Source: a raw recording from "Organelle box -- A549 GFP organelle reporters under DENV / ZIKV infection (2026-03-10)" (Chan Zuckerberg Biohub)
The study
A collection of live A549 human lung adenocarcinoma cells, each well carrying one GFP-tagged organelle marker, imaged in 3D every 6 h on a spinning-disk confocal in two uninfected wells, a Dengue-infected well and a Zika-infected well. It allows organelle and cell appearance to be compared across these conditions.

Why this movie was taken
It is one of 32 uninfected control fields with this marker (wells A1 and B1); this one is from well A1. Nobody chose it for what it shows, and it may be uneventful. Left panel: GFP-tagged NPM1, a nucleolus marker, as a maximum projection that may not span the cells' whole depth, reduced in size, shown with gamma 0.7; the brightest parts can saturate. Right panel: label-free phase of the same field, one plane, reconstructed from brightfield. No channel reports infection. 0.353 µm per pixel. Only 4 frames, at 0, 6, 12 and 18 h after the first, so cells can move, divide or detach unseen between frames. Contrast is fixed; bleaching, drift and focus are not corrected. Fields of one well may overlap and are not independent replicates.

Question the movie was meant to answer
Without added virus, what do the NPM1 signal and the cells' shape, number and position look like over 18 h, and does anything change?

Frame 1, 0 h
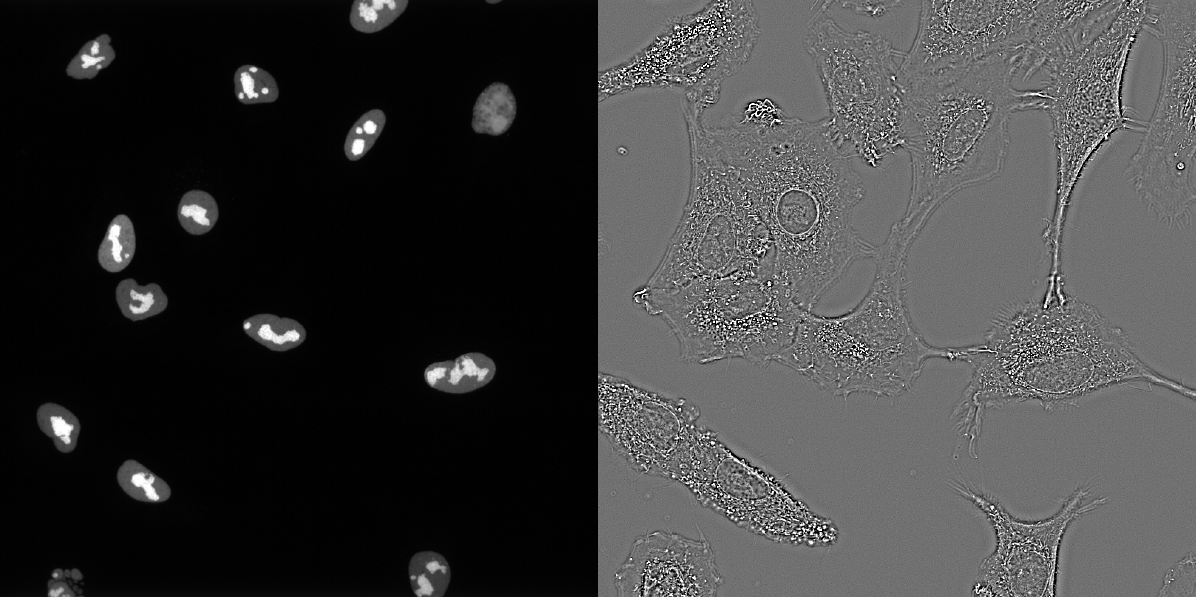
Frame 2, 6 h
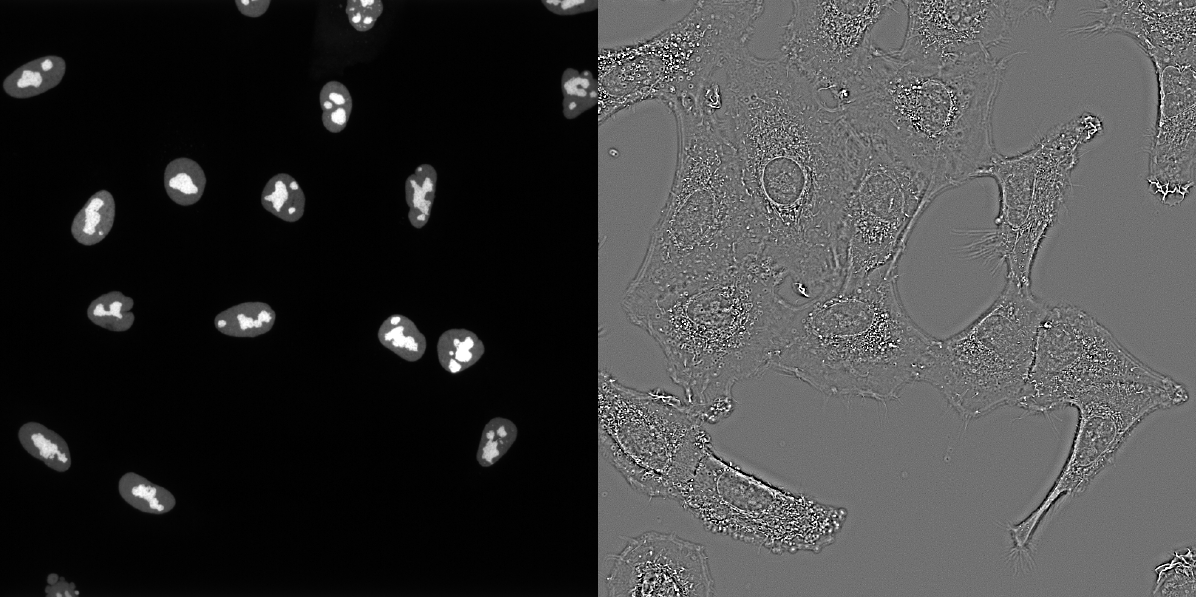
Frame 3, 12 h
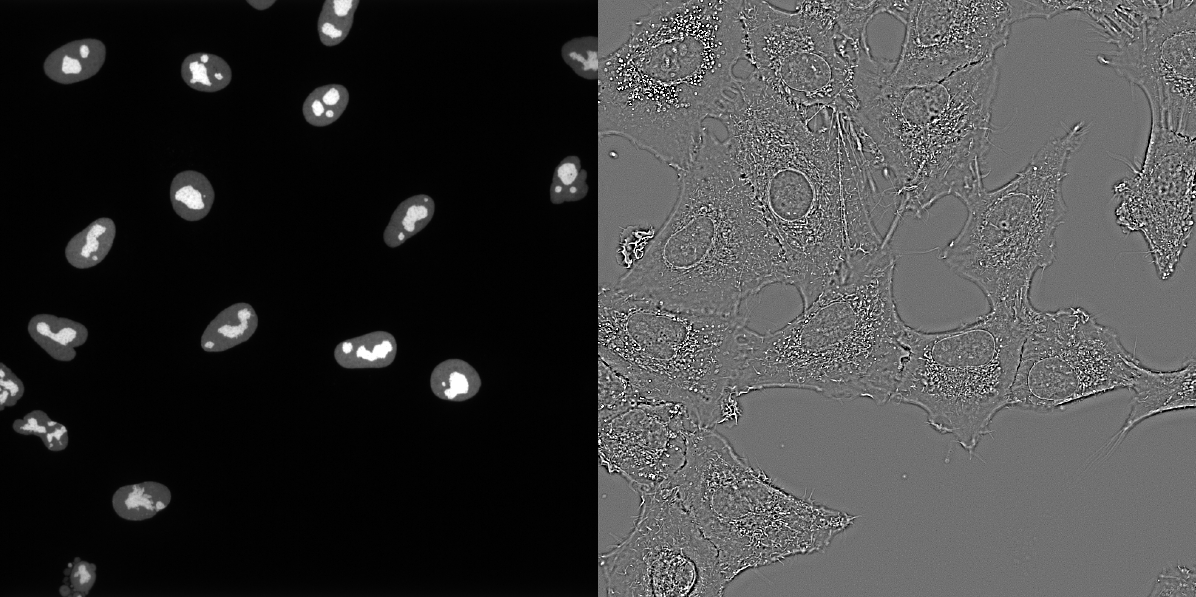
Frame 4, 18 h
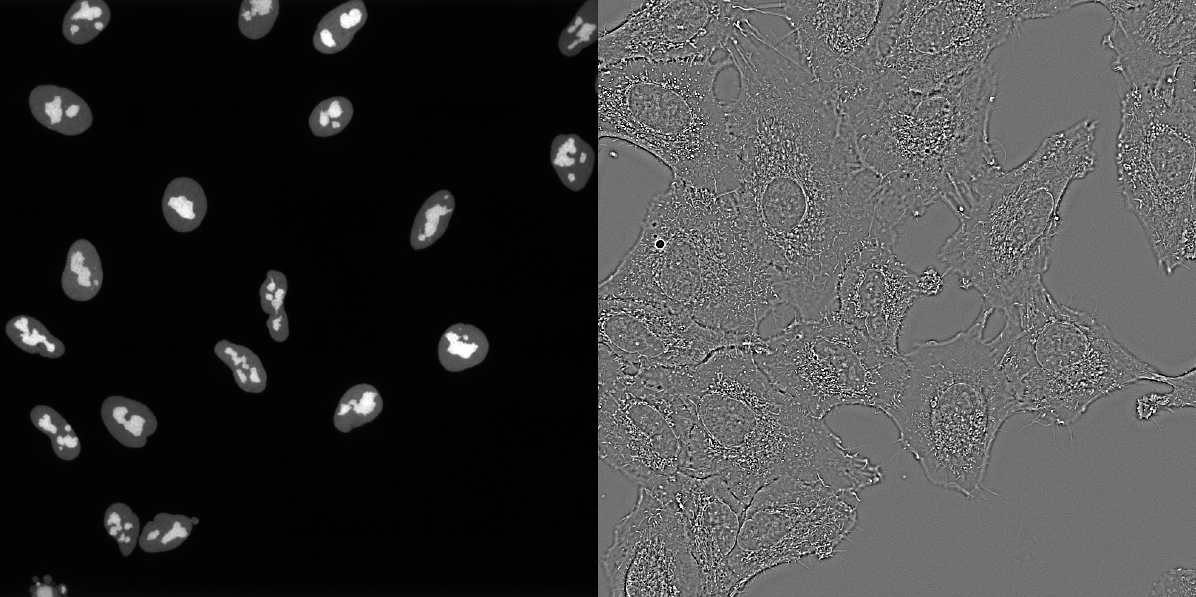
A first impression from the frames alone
A nucleus ringed by many small NPM1-positive bodies persists for 18 h in a living cell. Seen: small round NPM1-containing bodies surround a dim main nucleus at 0 h. A similarly surrounded nucleus is at the same border in every later frame, and at 12 h at least one body has its own bright spot. The cell stays spread and adherent. Known: micronuclei form after missegregation and often have faulty envelopes. Inference: these bodies are import-competent micronuclei or lobes of a multilobed nucleus. If the bright spot is a true nucleolus, that body would carry rDNA and build its own nucleolus outside the main nucleus. So many bodies in a surviving uninfected cell matter for the control baseline, because the pattern could be scored as a virus effect in infected wells.

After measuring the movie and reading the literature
Nucleus ringed by tiny nuclei, some with nucleoli
In an uninfected lung cancer cell culture, one small nucleus surrounded by many tiny round nucleus-like bodies, a few with what looks like their own nucleolus, was present at all four time points over 18 hours, most likely a heavily micronucleated cell left by an abnormal division.

The tests that would settle identity (DNA, lamin and rDNA labels, and the unprojected stack) cannot be run here. What follows is morphology from one nucleus, with a smaller second example.

Human nucleoli form around ribosomal gene arrays; NPM1 fills the nucleolus and, more weakly, the nucleoplasm (established knowledge). A small compartment with NPM1 near nucleoplasmic level should have a working envelope, and a brighter core may mark ribosomal genes (inference).

The observation holds. At the bottom-left border one nucleus is accompanied by roughly five to ten round bodies in 4 of 4 frames. Most reach 11-36 in gamma-undone signal, against 30-41 in main nucleoplasm and about 0.3-2 in background. Bright spots occur in every frame, not only at 12 h as first written, but a rim around the core is clear in just two bodies, at 0 h and 18 h. At 18 h that core reaches 123, near the main nucleolus at 137. The main nucleus is small, about 74 µm² at 12 h against 169-271 µm² for whole neighbours at a looser threshold. The cell looks spread. Against persistence, bodies cannot be followed, their number changes, and the complex is always cut by the border.

None of five other movies showed so many bodies. One nucleus in uninfected1_4, same well, gives a cleaner case: two bodies in all four frames by eye, one largely filled with bright NPM1, one not. Measurement separated them only at 12 h, maxima 156 and 30.

The best explanation is a multi-micronucleated cell. The faulty division is inferred; none was seen. Retained NPM1 argues against ruptured envelopes, and intact nucleoli argue against apoptosis. Joined lobes remain possible for touching bodies, since projection can hide gaps or bridges. A thick phase edge encloses the complex at 12 h, so an engulfed cell is a minor rival.

The record has no paper. The nearest result opened is in barley, where some but not all micronuclei keep active ribosomal genes. Persistence of most micronuclei is known in live HeLa cells and import in PtK1. What is left is a live, untreated human example with NPM1: a new case of a known kind. I found no closer live case, but the searches covered only open titles and abstracts. Its use is modest: such a nucleus exists in a well without added virus, so this appearance alone should not be scored as infection. No rate or comparison with infected wells is claimed.

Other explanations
1. Lobes or blebs joined to one multilobed nucleus (about 10%; some bodies may be). For: several touch in projection; lobed nuclei are common here. Against: separate round bodies with gaps. Needs the z-stack.
2. Cell-in-cell (about 5%). For: at 12 h a thick dark phase edge and granular material enclose nucleus and bodies, and a host nucleus could lie below the border. Against: no second nucleus in view; the granular zone fits a thick perinuclear region.
3. Apoptotic fragmentation (about 2%). Against: sharp nucleoli and a spread cell throughout.
4. NPM1 droplets without chromatin (about 3%). Against: nucleoplasm-level bodies up to about 4 µm, two with a separate core. Rimless dots remain open.
5. Projection, display or compression artefact: see tried_and_rejected; cannot make isolated round bodies in four independent frames, but can confuse touching ones.
6. Different micronucleated cells at different times (about 10-15%; compatible with the main explanation, but it would remove the persistence claim).

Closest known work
Nearest: PMC4892555 (opened, passages). Barley after maleic hydrazide; silver staining signals in 38.2% and 29.5% of micronuclei at two doses, with rRNA gene activity kept in micronuclei. Same: some micronuclei have nucleolar activity, others do not. Differs: fixed plant cells, induced damage, rDNA tested directly. Left as new: a live, untreated human example with NPM1, without the rDNA test.
PMC7502055 (opened, passages): HeLa H2B-GFP with etoposide, up to 96 h; most micronuclei persist, some cells carry several, degradation or extrusion rare or never. Same: persistence in living cells. Differs: DNA label, mostly induced, no nucleolar marker.
PMC6505630 (opened, passages): PtK1 micronuclei without rupture, importing 53BP1, with transport perhaps partly impaired. Same: import. Differs: no nucleolar result in the passages returned.
PMC9968706 (not opened; abstract): persistence with other agents.
PMC6942050, PMC3963894, PMC13228289 (keyword look-ups): NORs or acrocentrics; no nucleolus-bearing micronuclei in the matches. PMC6721583 (keyword look-up): no nucleolar result in the passages.
Older work on nucleoli in micronucleated PtK1 cells is recalled only; the search did not find it, so novelty is not claimed.

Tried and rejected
Watershed merged touching bodies, so LoG blobs plus eye were used; LoG also marks background and nucleolar blobs. Isolated-object counting missed the visible uninfected1_4 pair and is not used as a negative. In a check that pair was resolved only at 12 h: merged at 0 h, neither body segmented at 6 h, only the NPM1-poor body at 18 h. Saturation and fixed-frame artefacts rejected: spots are unsaturated and the complex moves. Projection could place a nucleolus over a touching body or hide a joining bridge outside the projected depth; gamma makes dim bodies look brighter. Neither explains the separated bodies. Brightness over time may be bleaching or focus and is not interpreted. One Dengue and one Zika field are too few for any infection comparison.

